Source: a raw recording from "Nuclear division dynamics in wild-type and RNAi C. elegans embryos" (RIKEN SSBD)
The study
A collection of 3D time-lapse DIC recordings of early C. elegans embryos, either wild type or with one gene silenced by RNAi, made to measure nuclear division dynamics.

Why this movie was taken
It is one recording of many, and was not chosen for what it shows, so it may be uneventful. It films one embryo after RNAi of lit-1 (W06F12.1a). Imaging is label-free DIC: there is no fluorescent marker, and grey levels reflect optical relief, not the amount of any molecule. The six panels are six focal planes of the same embryo, 3.5 µm apart, in reading order; they are not six embryos or six times. A nucleus can pass from one panel to the next. There are 180 frames, 40 s apart, from 0 to 119.3 min of recording; time since fertilisation is not recorded. Scale 0.158 µm per pixel. Anterior is not marked. Each frame was shrunk and divided by its median brightness, so overall brightness changes over time cannot be interpreted. Thirty frames are missing from this copy and appear black. How strongly the gene was silenced in this embryo is not stated.

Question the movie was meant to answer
When and where do nuclei divide in an early embryo after lit-1 RNAi, and does this differ from wild type?

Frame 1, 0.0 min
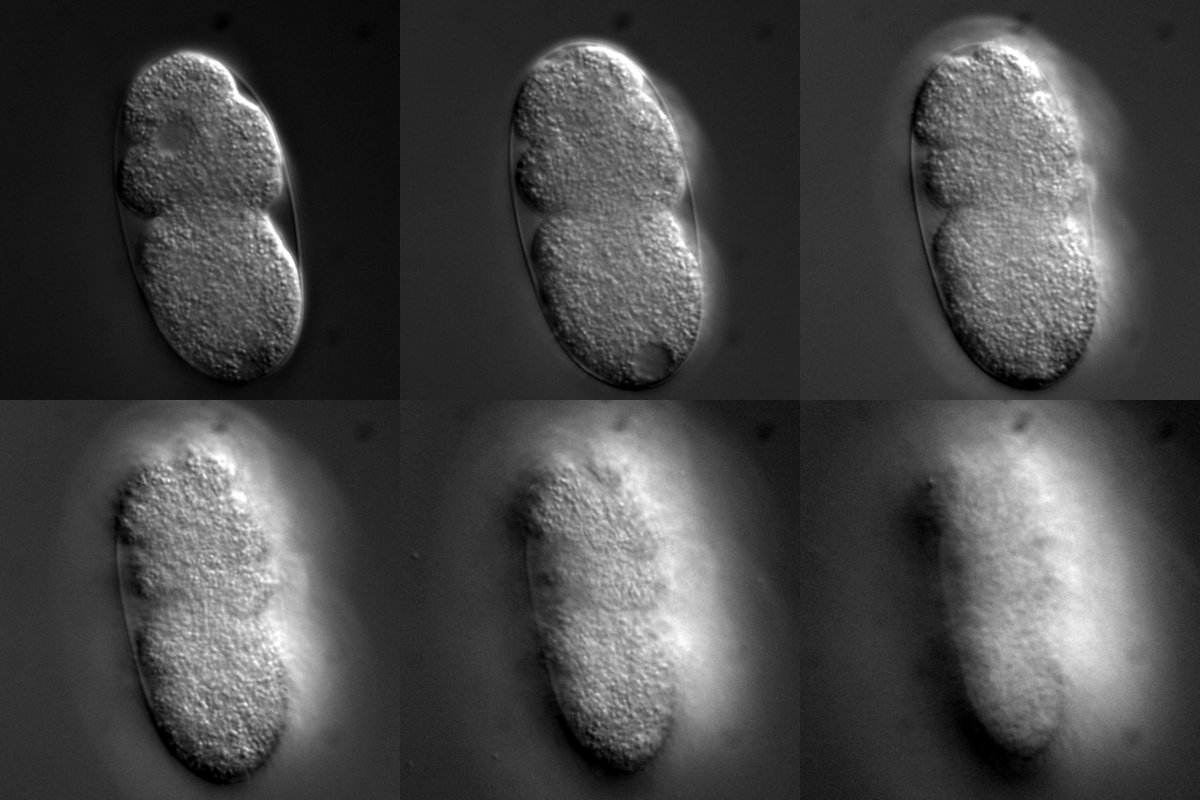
This is a one-cell *C. elegans* zygote before its first mitosis, when the actomyosin cortex sets up the head-to-tail axis. In wild type, a cue from the sperm centrosome relaxes the posterior cortex. Myosin flows anteriorly, PAR proteins sort into opposing domains, and the maternal pronucleus migrates to meet the paternal one. The zygote then divides unequally into AB and P1, beginning a stereotyped series of asynchronous divisions.

LIT-1 is a Nemo-like kinase that, with the β-catenin WRM-1, lowers nuclear POP-1/TCF in one daughter of many later divisions. In other work, its loss makes the E blastomere behave like its sister MS, so E's daughters divide too early. Any effect here is therefore expected after the four-cell stage, not now.

The zygote appears to be in pseudocleavage: a deep constriction girdles its middle, but granular cytoplasm runs through it unbroken, so this is probably not cytokinesis. One half is pinched by further furrows while the other is smooth, as expected of a contractile anterior and a relaxed posterior. Two granule-free pronuclei lie far apart: one in the ruffled half, probably maternal, and one against the smooth pole, probably paternal. Polarity thus looks under way, with the pronuclei not yet met.

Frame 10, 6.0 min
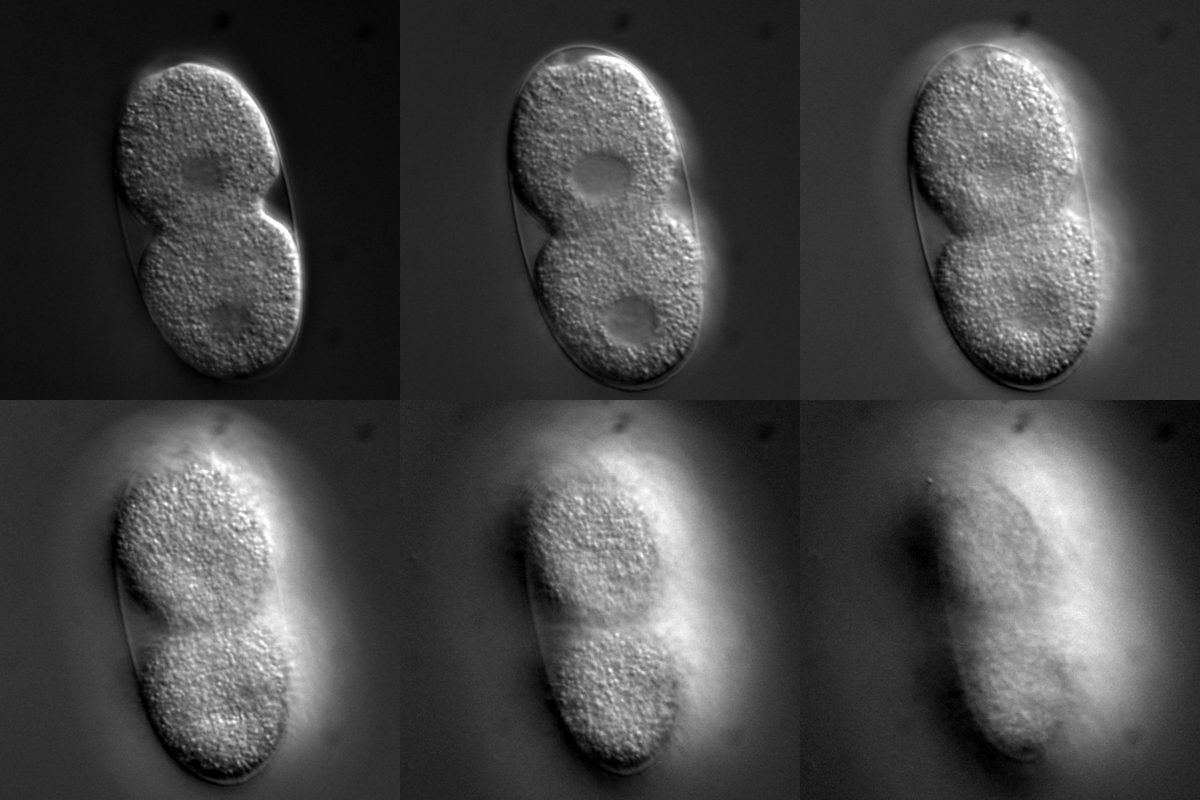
The zygote is bringing its pronuclei together while its cortical contractility gathers into a single pseudocleavage furrow. The presumed maternal pronucleus moves from the upper half's flank toward the constriction, and the paternal one leaves the posterior cortex for the middle of its half. Both enlarge, consistent with nuclear import and chromatin decondensation before mitosis. In other work, dynein draws the maternal pronucleus along microtubules from the sperm centrosomes, whose asters also help center the paternal one. That is probably happening here, though no asters can be resolved.

The anterior ruffles persist to about 2.7 min, then smooth out. The main furrow is deepest around 4 to 5 min, then appears to begin opening. By 6 min a broad granular neck still joins the halves, and the pronuclei have not met, so this supports pseudocleavage over cytokinesis. Relaxation probably reflects falling actomyosin tension as polarity passes into its maintenance phase. Nothing here departs obviously from wild type.

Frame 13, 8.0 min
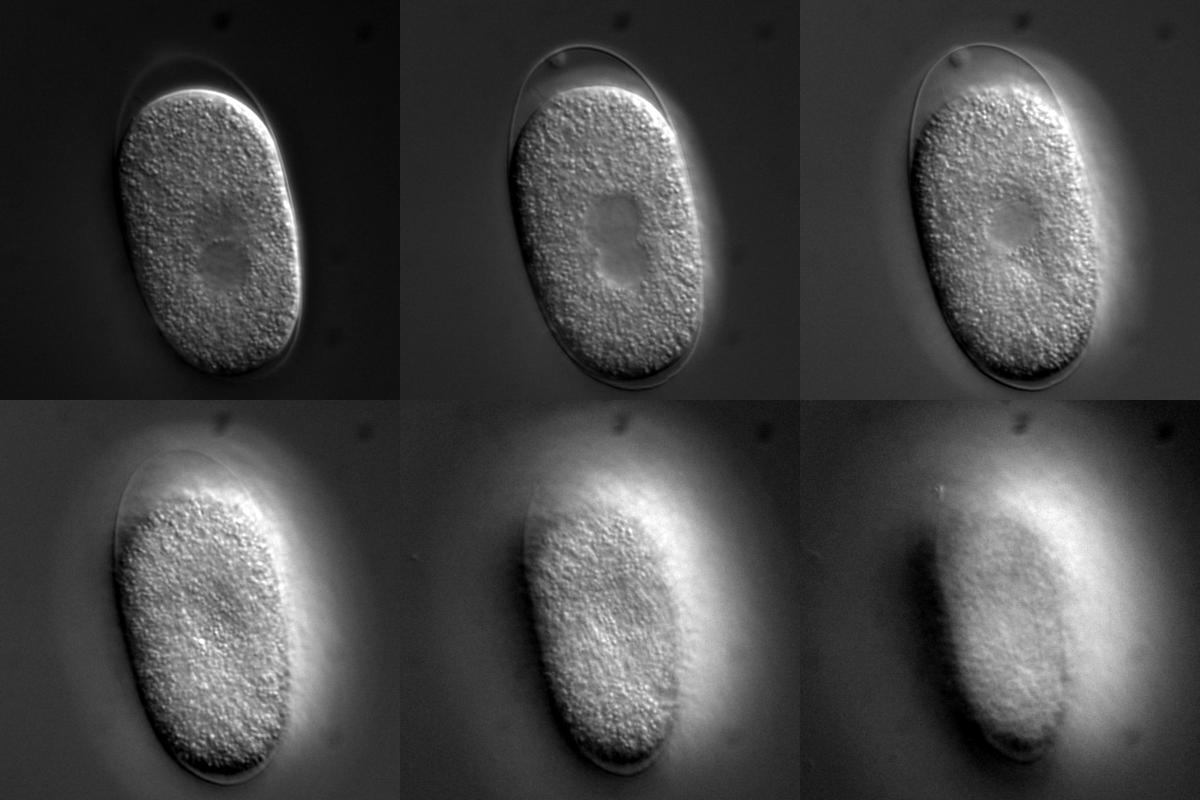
The zygote has brought its pronuclei together and relaxed its pseudocleavage furrow, so the halves were never separate cells. The maternal pronucleus crosses the constriction zone by 6.7 min, covering roughly 10 µm in 40 s, while the paternal one advances only about 3 µm to meet it. Such a fast final approach is expected of dynein pulling along astral microtubules once they capture the maternal pronucleus, although streaming as the furrow relaxes may add to it.

They meet between 6.7 and 8.0 min, and by 8.0 min lie pressed together as two distinct lobes, so their envelopes are probably still intact. In this last step the paternal pronucleus moves about 6 µm forward while the maternal one, having arrived, shifts only about 1 µm. The pair now lies close to the middle of the rounded cell. This looks like centration, in which the asters carry the paternal pronucleus and then the joined pair forward.

The furrow is shallow by 6.7 min and gone by 8.0 min, consistent with cortical relaxation. The rounded cell has withdrawn from the anterior eggshell, where a small body, probably a polar body, supports the assigned axis. Nothing yet suggests a lit-1 effect.

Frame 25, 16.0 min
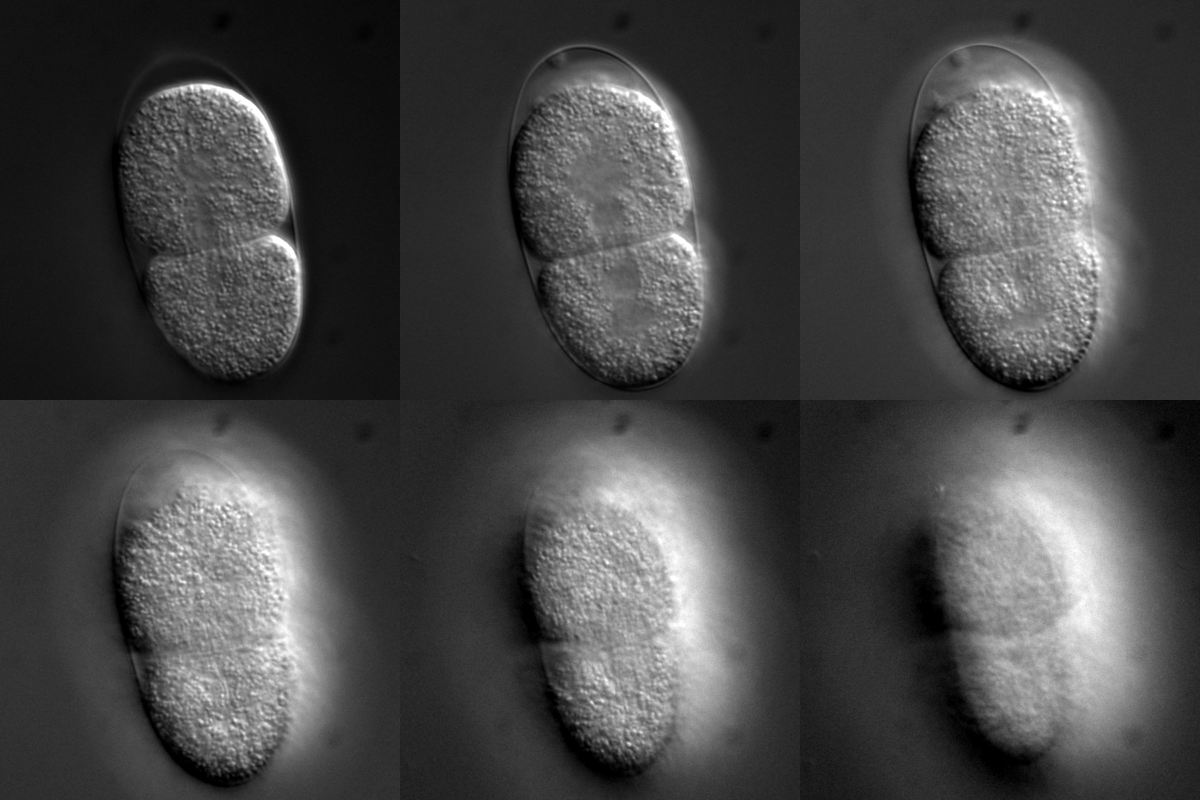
The zygote has completed its first mitosis and divided unequally into a larger AB and a smaller P1. By 9.3 min the pronuclei lie almost one above the other through the embryo's depth rather than along its long axis. The centrosome pair has probably turned with them, as dynein pulling on cortically anchored microtubules does in wild type, aligning the future spindle head to tail.

The pronuclear outlines fade from 10.7 min and are gone by about 12 min, consistent with envelope breakdown. A granule-free spindle region then elongates lengthwise by 13.3 min. PAR-dependent stronger pulling from the posterior probably shifts the spindle backward, explaining the off-center cut.

The furrow is absent at 13.3 min, deep by 14.7 min, and has become a continuous boundary by 16.0 min. Unlike pseudocleavage, this ingression separates cells. Clear zones in both daughters are probably centrosomal cytoplasm and reforming nuclei. Asymmetry looks normal, so no lit-1 effect is evident.

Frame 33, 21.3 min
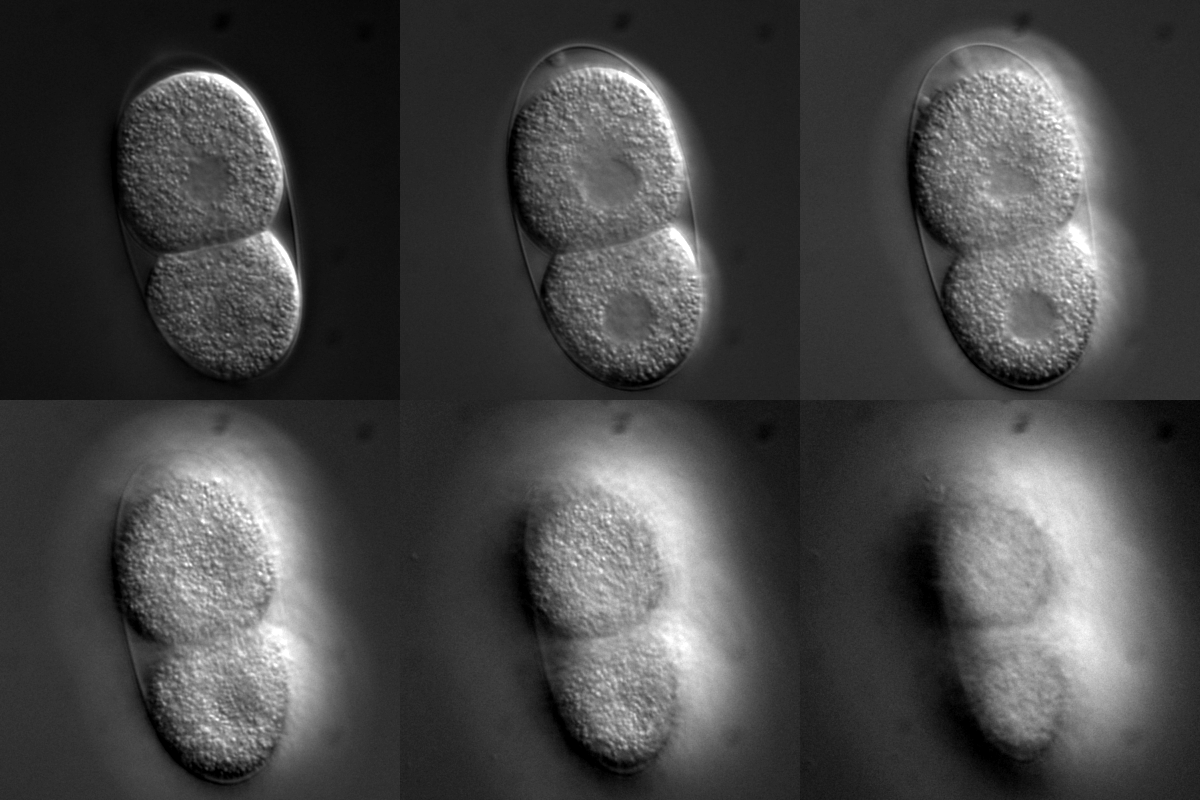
AB and P1 pass through their brief interphase, rebuilding and enlarging their nuclei, which in these rapid early cycles probably means S phase leading straight into mitosis. At 16.0–16.7 min each cell holds only irregular granule-free zones. A transverse clear band in posterior P1 is probably centrosomal cytoplasm, flattened by posterior cortical pulling. Distinct nuclei emerge by 18.0–18.7 min and swell, as expected of import into resealed envelopes.

Both nuclei also shift about 2–3 µm away from the shared boundary toward their cells' centers, probably drawn by their outward-lying centrosomes. By 21.3 min AB's nucleus is larger than P1's and joins less sharply bounded clear areas, probably its separating centrosomes, while P1's nucleus remains crisp and round. AB has also rounded up, deepening the cleft with P1. This suggests AB is nearer mitosis, as in wild type, where AB has more PLK-1 and less checkpoint delay. Neither nucleus has clearly broken down, and no lit-1 effect is apparent.

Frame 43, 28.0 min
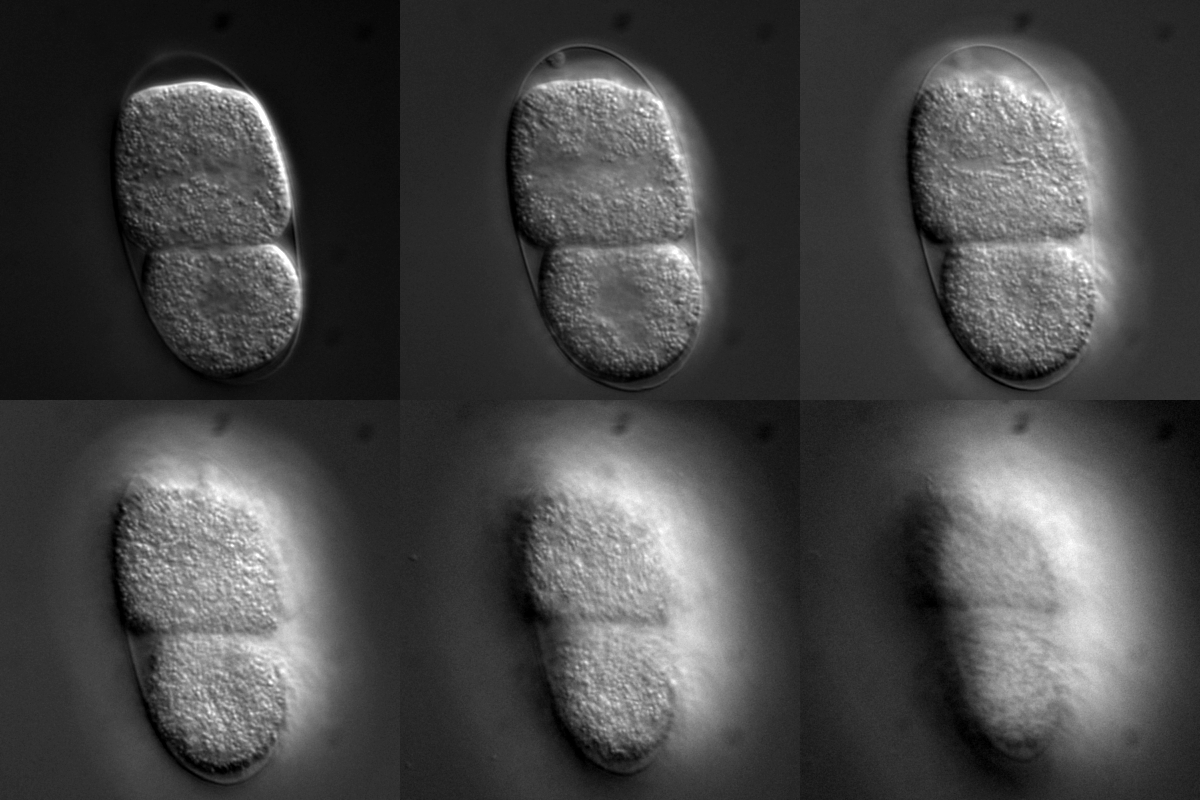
AB has entered mitosis ahead of P1 and is building a spindle across the head-to-tail axis. AB's nucleus stays distinct to 24.7 min, then loses its outline by 26.0–26.7 min, consistent with envelope breakdown. Granules line up radially around a nearby clear center, probably along astral microtubules. By 28.0 min a granule-free band spans much of AB's width, suggesting a spindle elongating in anaphase, although chromosomes cannot be resolved. AB also flattens at its anterior end and against P1. Astral pushing or pulling and cortical tension probably contribute, but no cleavage furrow is visible yet.

P1's nucleus remains crisp through 26.7 min, while shifting a few micrometers anteriorly and through the embryo's depth. This fits the nucleus–centrosome rotation that aligns P1's spindle lengthwise in wild type, though its centrosomes are unresolved. At 28.0 min its edge is diffuse, so envelope breakdown has probably begun, about two minutes after AB's. This lag preserves AB–P1 asynchrony, with no visible lit-1 effect.

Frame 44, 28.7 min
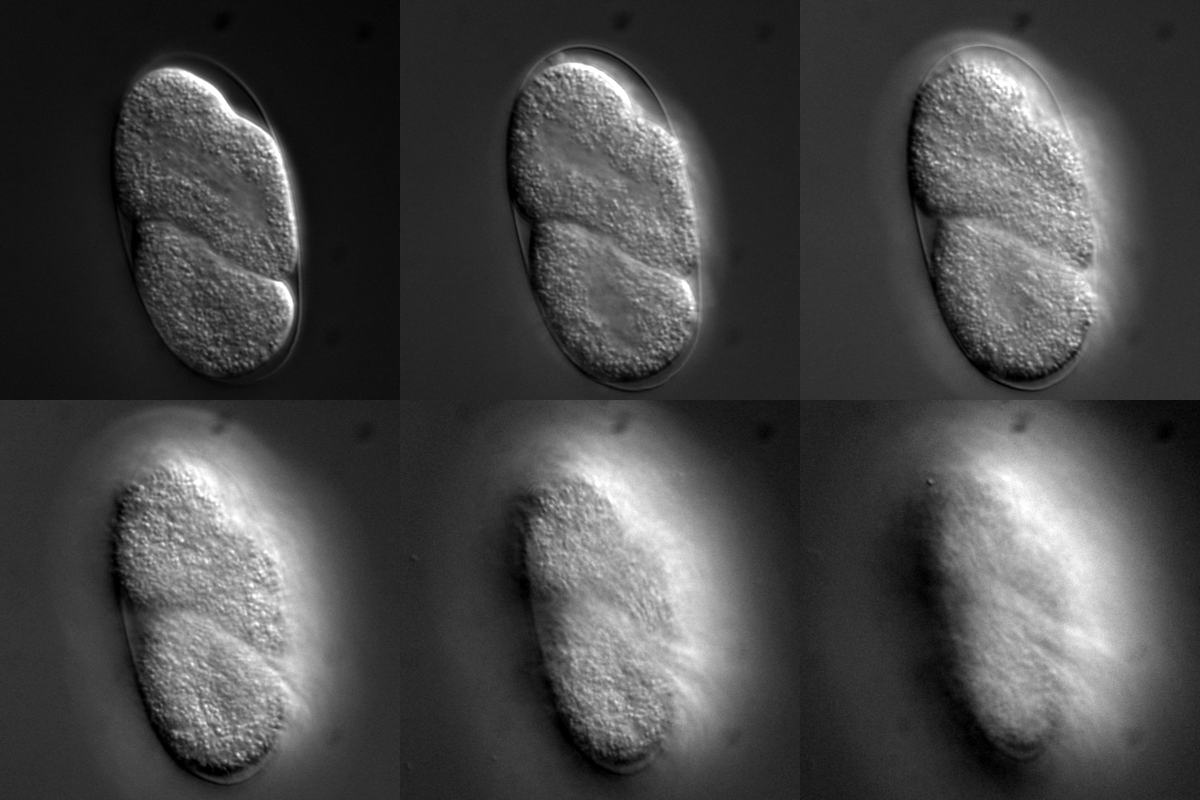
AB is in anaphase and starting cytokinesis, and its spindle has swung from transverse to oblique within 40 s. The granule-free spindle band now tilts roughly 25–30° to its former line. One side of AB has advanced into the free space at the anterior eggshell, while the other has slid several micrometers posteriorly along P1, tilting their once-flat boundary. In wild type, the elongating AB spindle is too long for the width of the shell and skews in this way, aided by cortical flows. The same probably happens here.

This turn breaks the embryo's second symmetry: the leading side should become ABa and the trailing side ABp, which would mark dorsal. A sharp notch in AB's anterior surface is probably the cleavage furrow starting from one side, though shear may deepen it.

P1's clear region persists without a crisp nuclear outline and looks elongated obliquely, fitting a forming spindle, but P1 has no furrow. AB's lead is kept, with no evident lit-1 effect.

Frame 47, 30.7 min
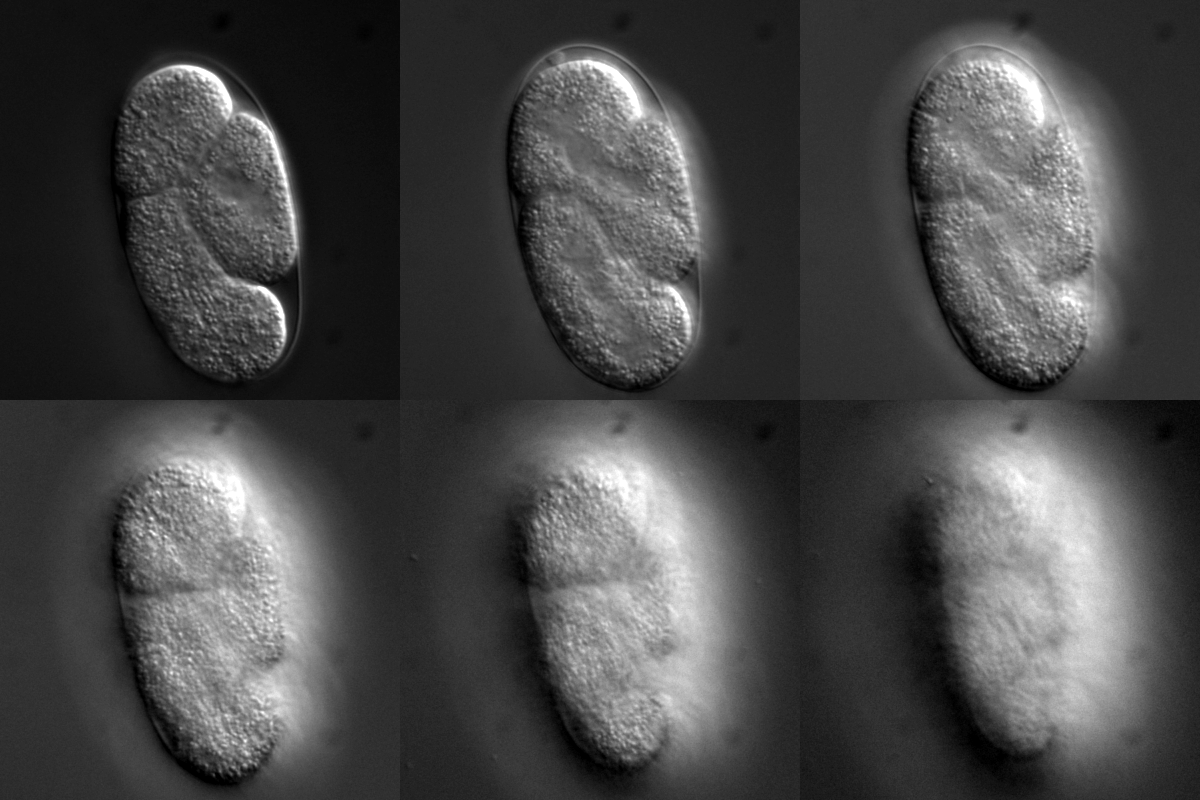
AB has nearly completed cytokinesis into anterior ABa and dorsal-side ABp, while P1 is elongating its own spindle in anaphase. The notch of 28.7 min deepens sharply by 29.3 min, and by 30.7 min a boundary runs inward from it to P1 in the upper plane, confirming a furrow. Clear cytoplasm still crosses part of this region one plane deeper, so closure there may be incomplete.

ABp now lies along one flank, while P1 has extended about 4 µm anteriorly along the opposite flank and abuts ABa. This skew begins the wild-type rhomboid arrangement, probably driven by spindle elongation within the confining shell.

P1's compact clear zone has stretched into a long oblique band reaching toward both ends, fitting anaphase. P1 has no clear furrow; the deep cleft beside it separates it from ABp. Its lag behind AB persists. P1's future daughters, EMS and P2, set up the Wnt signal that uses LIT-1, so no effect is expected yet or seen.

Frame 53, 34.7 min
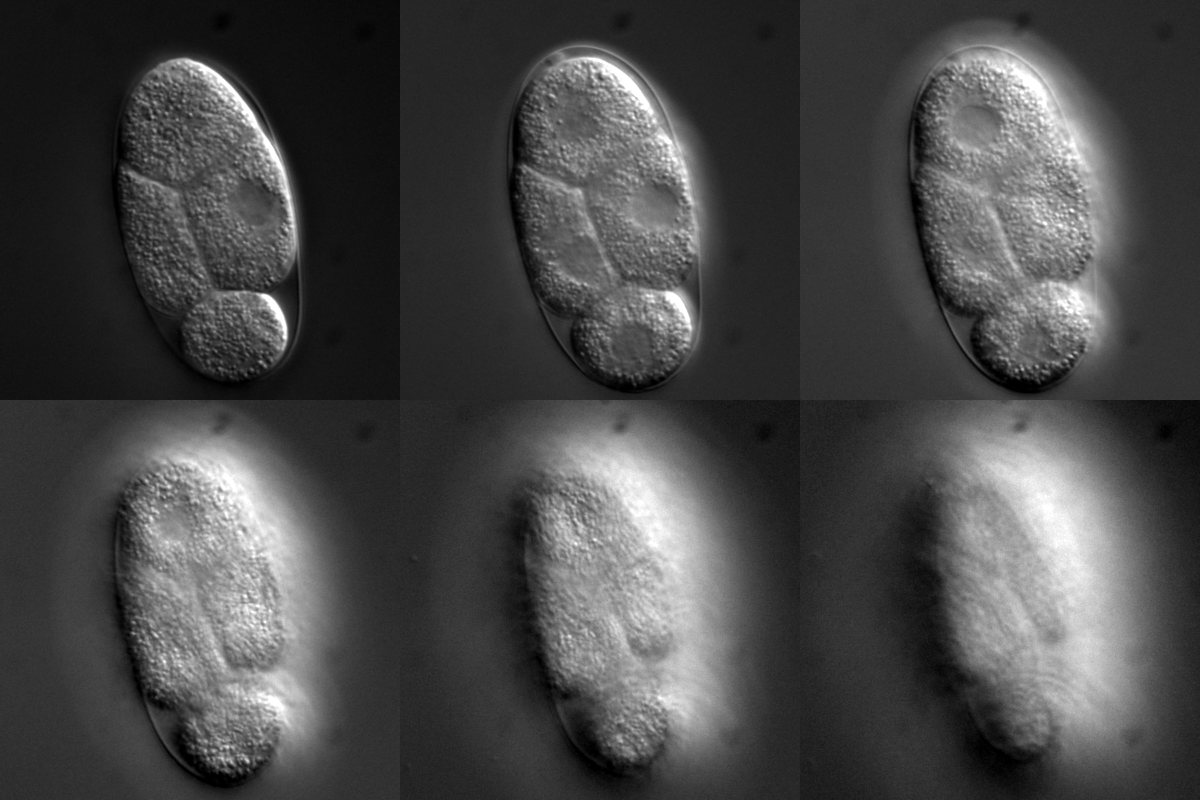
P1 has divided unequally into larger EMS and smaller, rounded posterior P2, producing the four-cell embryo. The furrow of this second posterior division is already deep by 31.3 min, within 40 s of P1 showing no clear constriction, and an EMS–P2 boundary is established by about 32.0 min. The off-center cut fits P1 having repolarized its PAR domains and displaced its spindle toward P2, as in wild type.

ABa and ABp lose the deep groove between them by 34.0 min as they press together, consistent with falling cortical tension and growing adhesion after cytokinesis. ABp now touches P2, and EMS lies opposite it, completing the rhomboid.

All four cells are rebuilding nuclei. Those of ABa and ABp emerge from about 32.7 min and are crisp by 34.7 min, whereas the EMS and P2 nuclei remain less sharply bounded, preserving the AB lead. P2 also contacts EMS, where Wnt and Src signaling polarizes EMS in wild type. LIT-1 loss should matter mainly after EMS divides; divisions so far look normal.

